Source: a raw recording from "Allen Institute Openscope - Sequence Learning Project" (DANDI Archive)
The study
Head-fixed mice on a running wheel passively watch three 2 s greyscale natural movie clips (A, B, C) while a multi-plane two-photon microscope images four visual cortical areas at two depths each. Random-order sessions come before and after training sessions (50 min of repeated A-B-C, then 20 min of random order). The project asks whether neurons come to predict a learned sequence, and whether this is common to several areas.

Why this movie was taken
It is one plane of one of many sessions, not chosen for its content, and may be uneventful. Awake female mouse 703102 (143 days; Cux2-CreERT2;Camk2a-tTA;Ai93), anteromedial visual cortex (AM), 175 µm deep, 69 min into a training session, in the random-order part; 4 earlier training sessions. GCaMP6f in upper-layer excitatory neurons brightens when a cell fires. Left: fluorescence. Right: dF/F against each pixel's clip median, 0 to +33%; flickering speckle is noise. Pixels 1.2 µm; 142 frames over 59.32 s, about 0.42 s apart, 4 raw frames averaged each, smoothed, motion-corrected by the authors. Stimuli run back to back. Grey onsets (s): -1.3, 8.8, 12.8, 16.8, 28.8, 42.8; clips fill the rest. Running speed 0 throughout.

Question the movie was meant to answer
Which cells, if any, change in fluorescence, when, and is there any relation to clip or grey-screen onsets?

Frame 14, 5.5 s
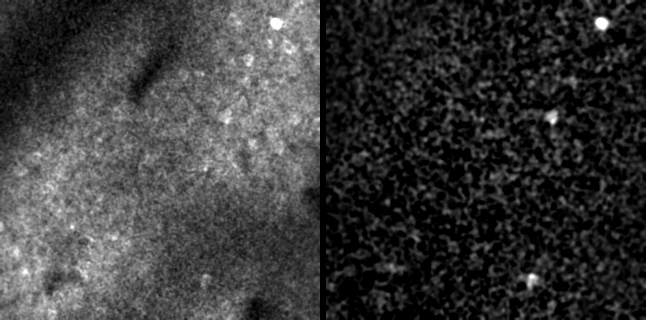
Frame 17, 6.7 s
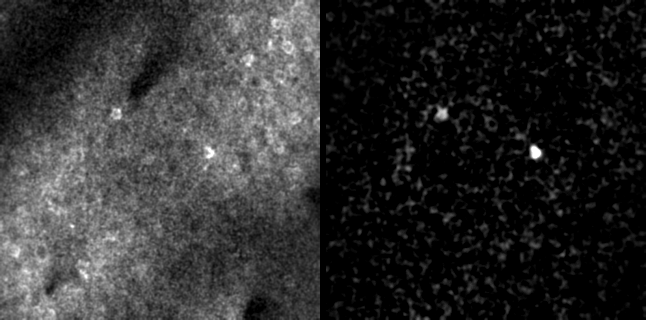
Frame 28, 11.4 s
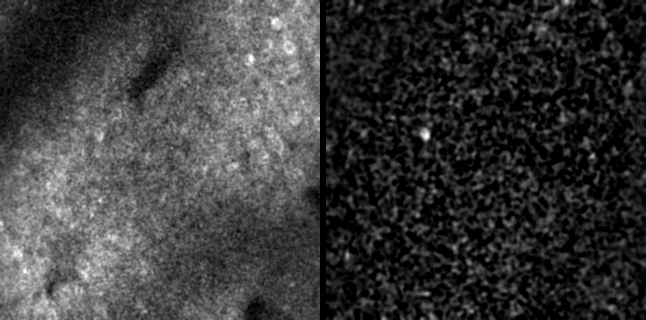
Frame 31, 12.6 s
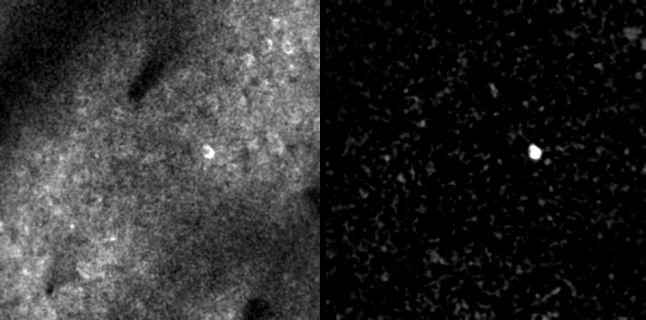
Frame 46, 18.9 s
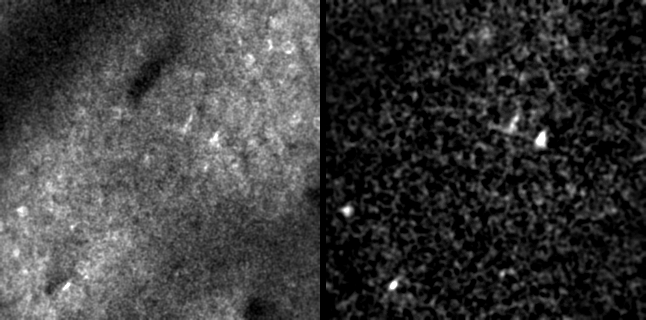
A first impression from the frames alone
A single layer 2/3 neuron in AM marks the last half second of clip B on all ten presentations, whatever follows. Seen: the neuron bursts 1.5-2.0 s into every B (4.6, 6.7, 12.6, 16.8, 32.4, 38.7, 46.7, 48.4-48.8, 54.7, 58.5 s) and is otherwise silent except while decaying. The next stimulus was B, A, grey or C, so it does not cause the burst. Established: layer 2/3 responses to natural stimuli usually vary from trial to trial, so ten of ten is unusually reliable. The back-to-back B clips (46.7 and 48.8 s) both saturate, so the cell shows no obvious adaptation within the display limit. It often fires as the background is falling (6.7, 12.6, 32.4, 54.7 s), which argues against a neuropil signal. Inference: it is tuned to late B content, or it is a learned marker that B is ending and C is due. The one behaviour that would separate these, its response before training, was not recorded here.

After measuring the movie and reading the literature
One neuron answers late clip B every time
One nerve cell in a higher visual area of a mouse brightens near the end of one 2 s film clip on all ten showings, and what looks like the same cell does so on all seven showings in a recording five days later, most simply because it responds to something shown late in that clip.

What is missing comes first. No recording of this cell before training, no clip images and no eye data were available, so cause and any role of learning are untested.

What is seen is clear. One soma in AM brightens late in 10 of 10 B clips and in 0 of 19 other fully recorded slots, for every soma size tried. The surround does not follow it and the image does not move. A small rise at 8.0 s belongs to an overlapping neighbour.

A second movie shows the same field five days later. Registration by mean image alone predicts a position within 1 px of the only late-B cell in a blind scan of 199 regions there. It answers 7 of 7 B clips and 0 of 22 others; no random position out of 1,491 does so. Together: 17 of 17 against 0 of 41, for one cell in one mouse.

Could the processing produce it? Each frame averages four raw frames (0.42 s), is smoothed, and dF/F is taken against the clip median. Averaging blurs onset: fits run from 1.5 to 1.9 s in this movie with kernel and stamp, so I claim no exact time. Display clipping hides true peaks. None of this can create B-only events, and they are present in the undivided left panel. The excerpt is one minute of a 20 min block, so reliability over the whole block is unknown; the later session is an independent excerpt and agrees.

What it means is inferred. The cell does not time clips in general. Its size does not depend on C following, and A before B brings no gain, though only two such trials exist. Other cells mark other moments, and 5 of 7 checked keep clip and phase later, while 2 do not. Late B is thus one position among several, and tuning to late-B content is the simplest account. A B-specific offset response became slightly more plausible on rechecking: the fastest kernel with start-stamped frames puts 7 of 17 onsets at or after 2.0 s. Against it, 6 of 7 trials sampled at 1.5 to 1.62 s are already bright. An LM cell that fires around the end of all seven B clips fits a salient image, an offset or a learned signal alike.

The nearest opened paper, PMC8397750, already shows movie episodes precise in time over weeks in V1. AM-PM movie-fields and untrained anticipatory-looking activity are also known. What remains is one unusually reliable, trackable AM example, worth checking in the pre-training session.

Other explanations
1. Learned end-of-B or C-is-due marker (about 0.08). For: all recordings of the cell follow A-B-C training; an LM cell does likewise. Against: no context effect, and other cells mark other phases. Not excluded.
2. B-specific offset response (about 0.04; raised after recheck). For: with start-stamped frames and the fastest kernel, 2 of 10 main trials and 5 of 7 later trials fit at or after 2.0 s. Against: of 7 trials sampled at 1.5 to 1.62 s, 6 already exceed z 4 (4 of 4 main, 2 of 3 later), and such frames end by about 2.0 s under either stamp; the other kernels give 17 of 17 before 2.0 s; it occurs before any next stimulus.
3. Stimulus-locked eye movement, pupil or arousal change late in B (about 0.03). The wheel is still in the main movie; no eye data.
4. Clip clock or duration signal (under 0.01): 0 of 41 other slots.
5. Motion, neuropil or neighbour (under 0.01): checks.
6. Chance (under 1e-6): a check and the later session.

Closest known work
NEAREST: PMC8397750 (opened, passages): excitatory neurons in awake mouse V1 give sparse episodes precise in time within a natural movie over weeks, with unstable gain. Same: a precise episode at a fixed movie time, kept over days. Differs, and all that is left as new: AM, 2 s clips in random order after sequence training, no miss in 17 for one cell.
PMC8397766 (opened, passages): V1 movie responses drift over weeks; reliability is skewed. Same: a reliable minority, some cells lost. Differs: V1, weekly sessions.
PMC10619982 (opened, passages): most AM-PM neurons have brief movie-fields, and visual selectivity survives scrambling. Differs: electrophysiology, several fields per cell, no sequence training.
PMC10849505 (opened, passages): V1 layer 2/3 ramping before the next sequence looked anticipatory but was there at baseline and unchanged by training. A caution against the learned reading. Differs: V1, brief sequence elements.
PMC7018721 (not opened, abstract): few highly responsive V1 neurons carry natural images.

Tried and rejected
Amplitude by next or previous stimulus: no effect (p 0.59, 0.18, 0.64). Second B larger in 3 of 3 B-B pairs over two sessions: n too small, not claimed. Absolute onset time and 20 ms precision as a headline: withdrawn, because they depend on kernel and frame stamp. The 0.09 s onset difference between sessions is within those uncertainties and 0.1 s metadata rounding. The field scan picks best clip and phase per cell without multiple-comparison control; its weak entries are not claims. Fewer reliable cells in other mice may reflect dimmer movies or fewer repeats.

